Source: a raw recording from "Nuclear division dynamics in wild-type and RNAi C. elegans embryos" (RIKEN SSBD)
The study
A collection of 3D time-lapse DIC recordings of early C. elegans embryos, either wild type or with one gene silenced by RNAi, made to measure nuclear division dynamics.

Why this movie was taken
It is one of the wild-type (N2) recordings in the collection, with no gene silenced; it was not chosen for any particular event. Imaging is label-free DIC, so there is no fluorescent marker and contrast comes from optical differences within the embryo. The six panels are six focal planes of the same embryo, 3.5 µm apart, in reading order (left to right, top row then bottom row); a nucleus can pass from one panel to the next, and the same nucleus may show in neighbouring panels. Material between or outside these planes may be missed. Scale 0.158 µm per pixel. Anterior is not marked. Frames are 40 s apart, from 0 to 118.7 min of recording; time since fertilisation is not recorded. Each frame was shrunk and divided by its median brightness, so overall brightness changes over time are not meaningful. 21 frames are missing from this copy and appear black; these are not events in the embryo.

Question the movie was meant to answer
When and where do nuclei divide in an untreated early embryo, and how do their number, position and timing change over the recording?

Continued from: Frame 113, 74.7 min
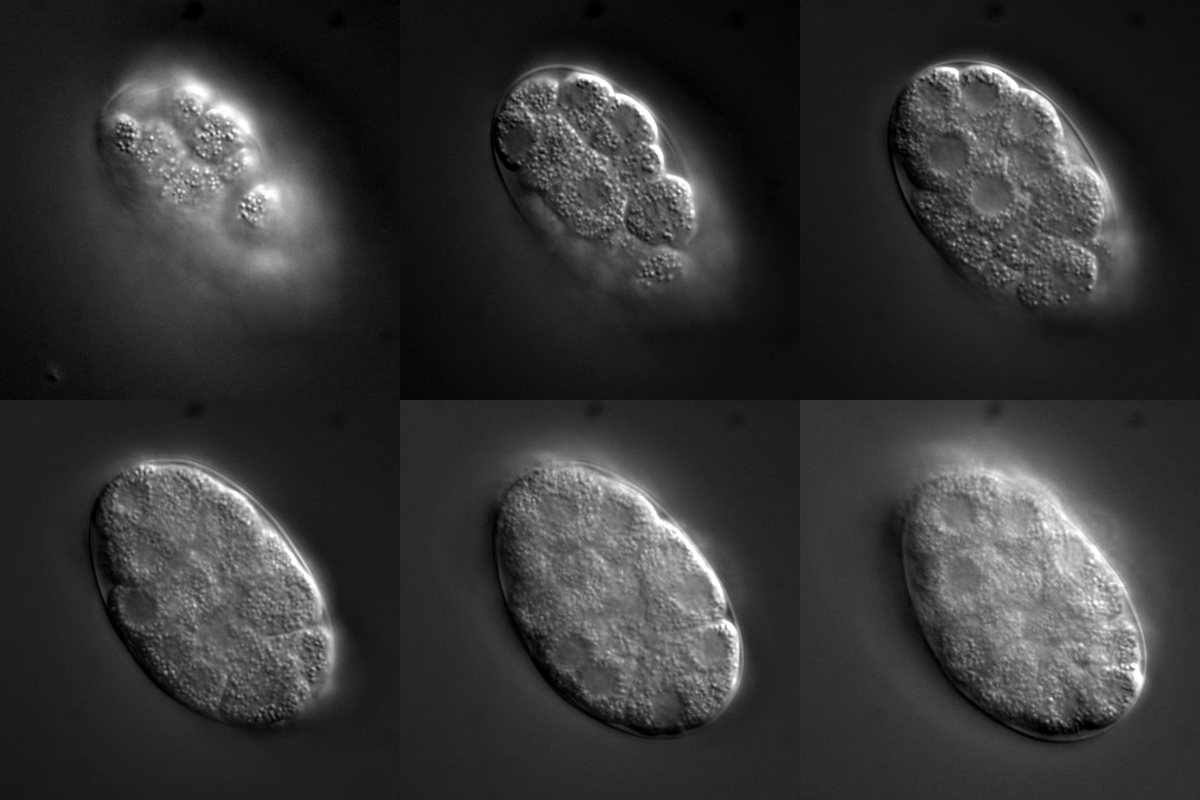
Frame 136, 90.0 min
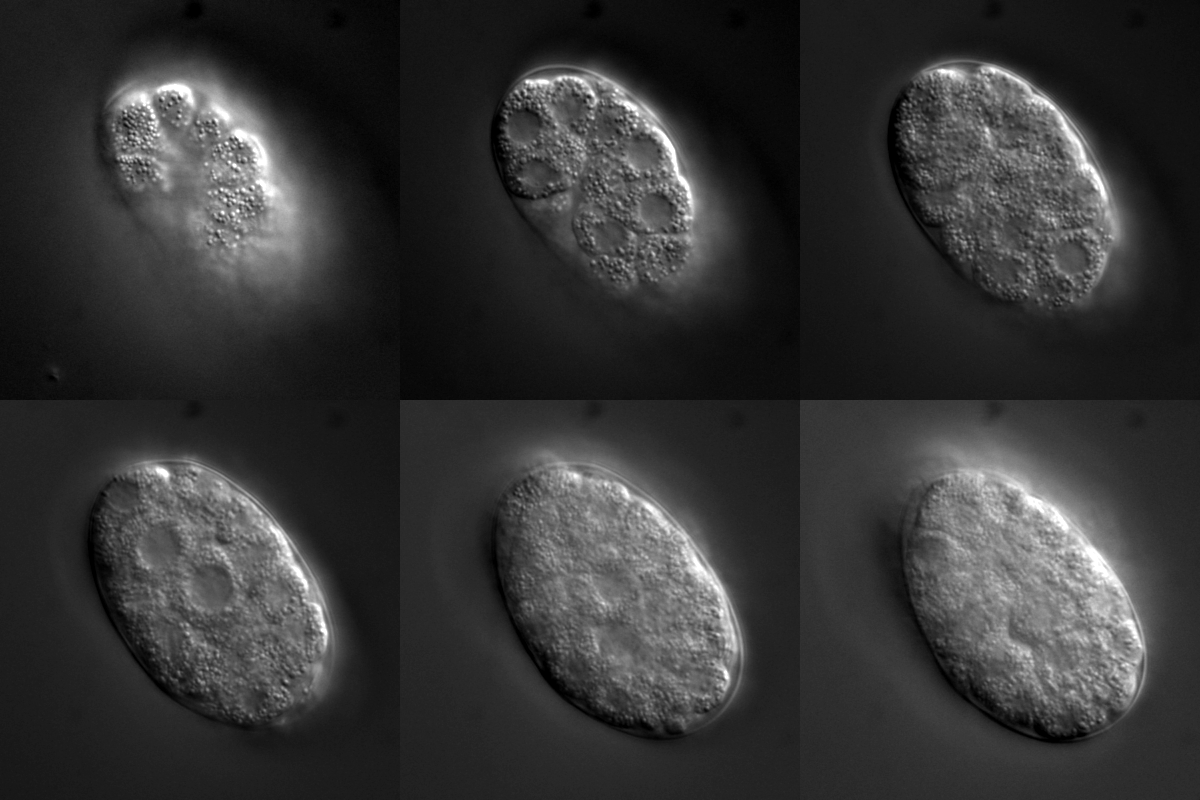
The two presumed E daughters sink into the embryo without dividing, which I now read as the start of gastrulation. Their surface caps leave the shallowest plane by 82.7 min, opening a depression ringed by neighbours. Their nuclei stay intact but sharpen about one plane deeper, the central one (probably Ea) by 82.7 min and its posterior partner (probably Ep) by 90.0 min. Neighbours move together above them. Rolling fits less well, since the flanking cells stay shallow. In other work, apical actomyosin helps bring Ea and Ep inward from the ventral surface, beginning at the 26-cell stage (PMC3583717), during a prolonged cycle. The shallow side is therefore probably ventral, as expected from EMS's descendants lying there.

The presumed MS granddaughters rebuild nuclei, several distinct by 90.0 min, so that division probably completed.

Deep nuclei, clear through about 87 min, have largely faded by 90.0 min, probably as AB descendants enter another mitosis. About 25 min after the last round, this would mean a lengthening AB cycle; loss of optical clarity may contribute.

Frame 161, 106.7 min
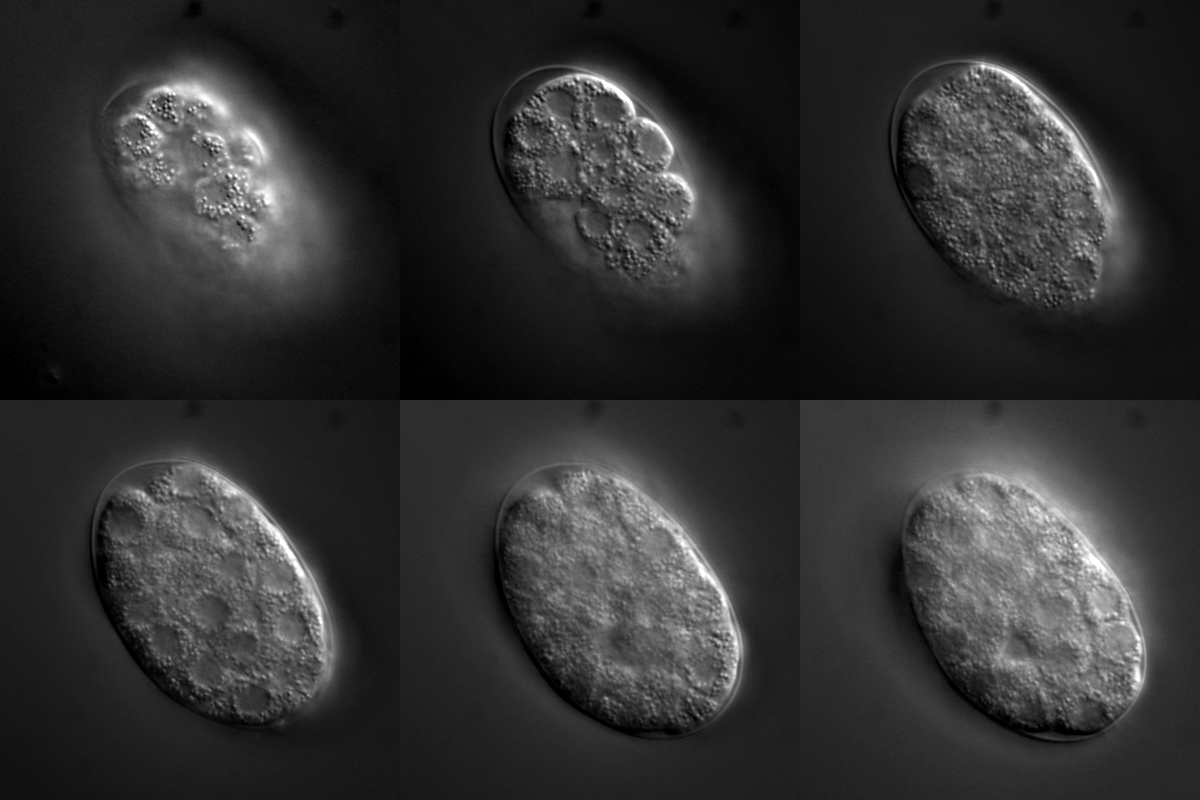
The internalised E daughters probably enter mitosis at last, about 40 min or more after E divided, and not together. The central one, probably Ea, keeps a sharp nucleus until 94.0 min and has lost it by about 95.4 min. Its posterior partner, probably Ep, still holds a clear disc then, which shrinks and fades at about 98–100 min. By 106.7 min several smaller discs occupy that depth, perhaps including four E-lineage nuclei, though AB descendants intermingle there. In other wild-type embryos this cycle lasts about 42 min and ends about 19 min after the MS daughters divide (PMC4152275), close to the timing here.

The presumed MS granddaughters follow. Their broad nuclei blur, and a large shallow cell rounds up at 98.7–101.4 min, then gives way to smaller cells by 104.0 min, fitting cytokinesis about 27 min after the last MS division. Neighbouring cells also crowd into the ventral depression, consistent with closure over the gut precursors.

Small deep discs reappear along the flanks, supporting AB mitosis near 90 min rather than a permanent loss of optical clarity. The cells also draw away from the shell at the posterior end, either by compaction or by shifting as a group; I cannot distinguish these.

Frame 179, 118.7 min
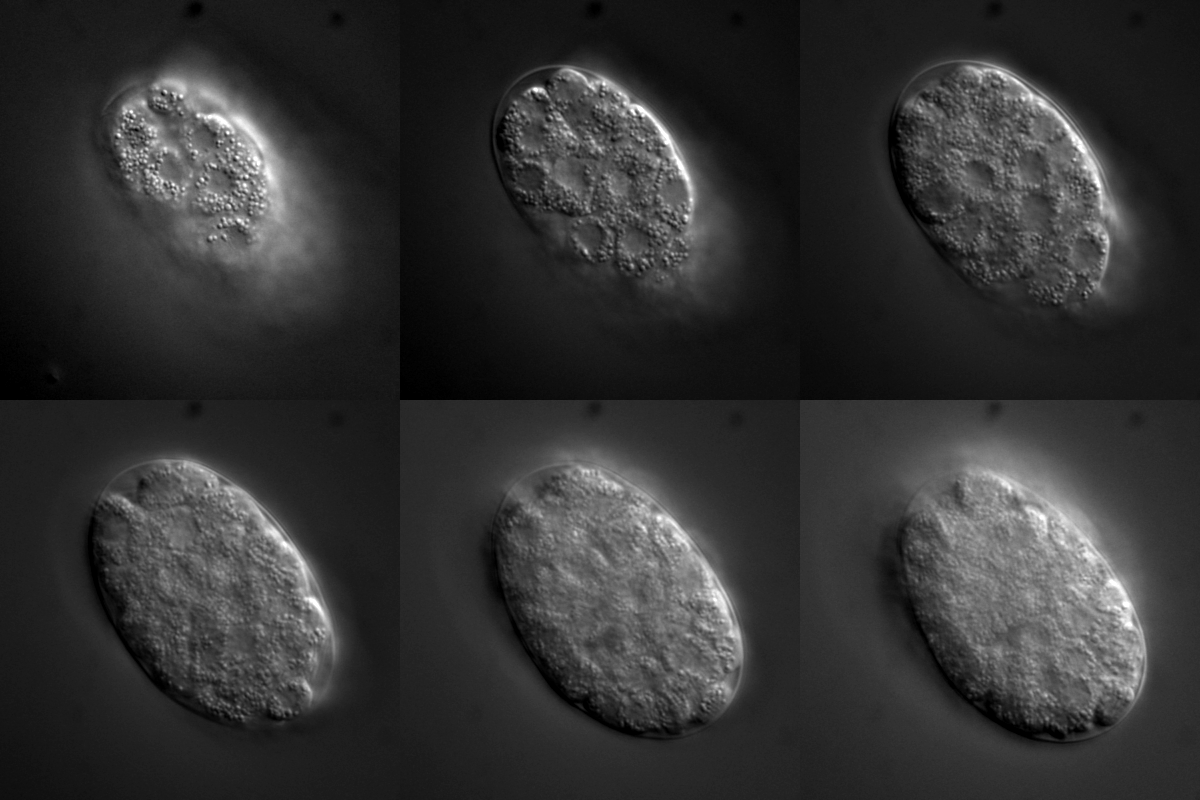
The ventral cells rebuild their nuclei and close together while a deeper set, probably AB descendants, starts another mitosis. Several shallow cells, which I take to be MS-lineage cells and their neighbours, regain broad, granule-free nuclei. Cells fill much of the ventral gap by 112.7–114.7 min, and the deep flank clefts flatten by 118.7 min. Falling cortical tension after division, with adhesion, probably drives this spreading; it also fits continued closure over the internalised E cells, though no E cell can be followed individually. Nuclei one plane further in become distinct from about 114.7 min and may include E daughters.

Discs in the three deeper planes stay clear until about 114.7 min, then mostly fade by 116.7–118.7 min, while cells round up at the embryo's edge. Envelope breakdown is likely, about 27 min after the previous AB round, which supports a lengthened AB cycle, though scattering through overlying cells may contribute. The recording ends before daughters resolve, so this round's completion and the final cell number remain uncertain.

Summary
The embryo partitions its cytoplasm by repeated mitosis, and lineage-specific clocks and contacts place the daughters. P0's pronuclei began about 9% of the embryo's length off centre, toward the future posterior end, centred by 2.0 min, and P0 cleaved into AB and P1 by 8.7 min. AB divided at about 19–21 min and P1 about two minutes later. The AB daughters divided across the focal planes at about 32–34 min, EMS at 36.7–37.3 min and P2 at about 39–40 min, giving eight cells. Later AB rounds came near 47–49, 62–65, 88–90 and probably 117–118 min. MS divided by 54.0 min and E by 55.3 min; P3 probably divided at about 64 min. E's daughters sank inward at about 75–90 min, probably starting gastrulation, then apparently entered mitosis at about 95 min (Ea) and 98–100 min (Ep).

Between about 31 and 41 min the cells rolled about the long axis, so that EMS's descendants, and thus the ventral side, came to lie shallow.

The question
The movie answers this well to the eight-cell stage: paired pronuclei at 0.0 min, two nuclei by 10.7 min, four by 24.7 min, and eight cells by 41.3 min. P0's division ran along the long axis, AB's was skewed, P1's, EMS's, MS's and E's were roughly longitudinal, and the AB daughters' ran through the focal planes. The count was then probably twelve by 52.7 min, 14 by 60.0 min and about 24 by 66.7 min, as AB, MS, E and P lineages fell out of step. The later totals assume unseen deep divisions. At 66.7 and 118.7 min shallow nuclei are sharp but deep ones are not, so the final number and many positions remain unknown.

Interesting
1. The presumed E daughters kept intact nuclei while sinking and lost them only at about 95–100 min, 40 min or more after E divided, against about 20 min for the MS daughters. In other wild-type embryos this cycle lasts about 42 min, and losing wee-1.1 shortens it without visibly harming gastrulation (PMC4152275), so the full delay may not be essential. I am fairly confident of the sinking, less so of the later mitosis. Test: image histone, membrane and myosin markers, and shorten the E cycle further to find when internalisation fails.

2. Presumed AB rounds lengthened from about 16 to 25 and then about 28 min. Deep nuclei faded near 90 min, returned by about 105 min and faded again at the end, so optical loss alone does not explain the rhythm. In other work cycle duration rises as AB cell volume falls (PMC4309120); maternal-factor depletion or checkpoint activity could also contribute. Confidence is fairly good for the first intervals, moderate for the last. Test: trace labelled nuclei in altered-size embryos and in checkpoint or replication-factor RNAi.

3. The roll overlapped the AB-daughter, EMS and P2 divisions: EMS's nucleus rose one to two planes from 30.7 to 34.0 min, and an ABa daughter's sank about 7 µm from 36.0 to 40.7 min. In other work ABa and ABp show chiral cortical flows as they divide (PMC7394549); such flows or spindle elongation in a tight shell could turn the group. Confidence is good for the motion, low for the cause. Test: track cortical myosin and membranes with and without shell compression, and inhibit cortical flow.

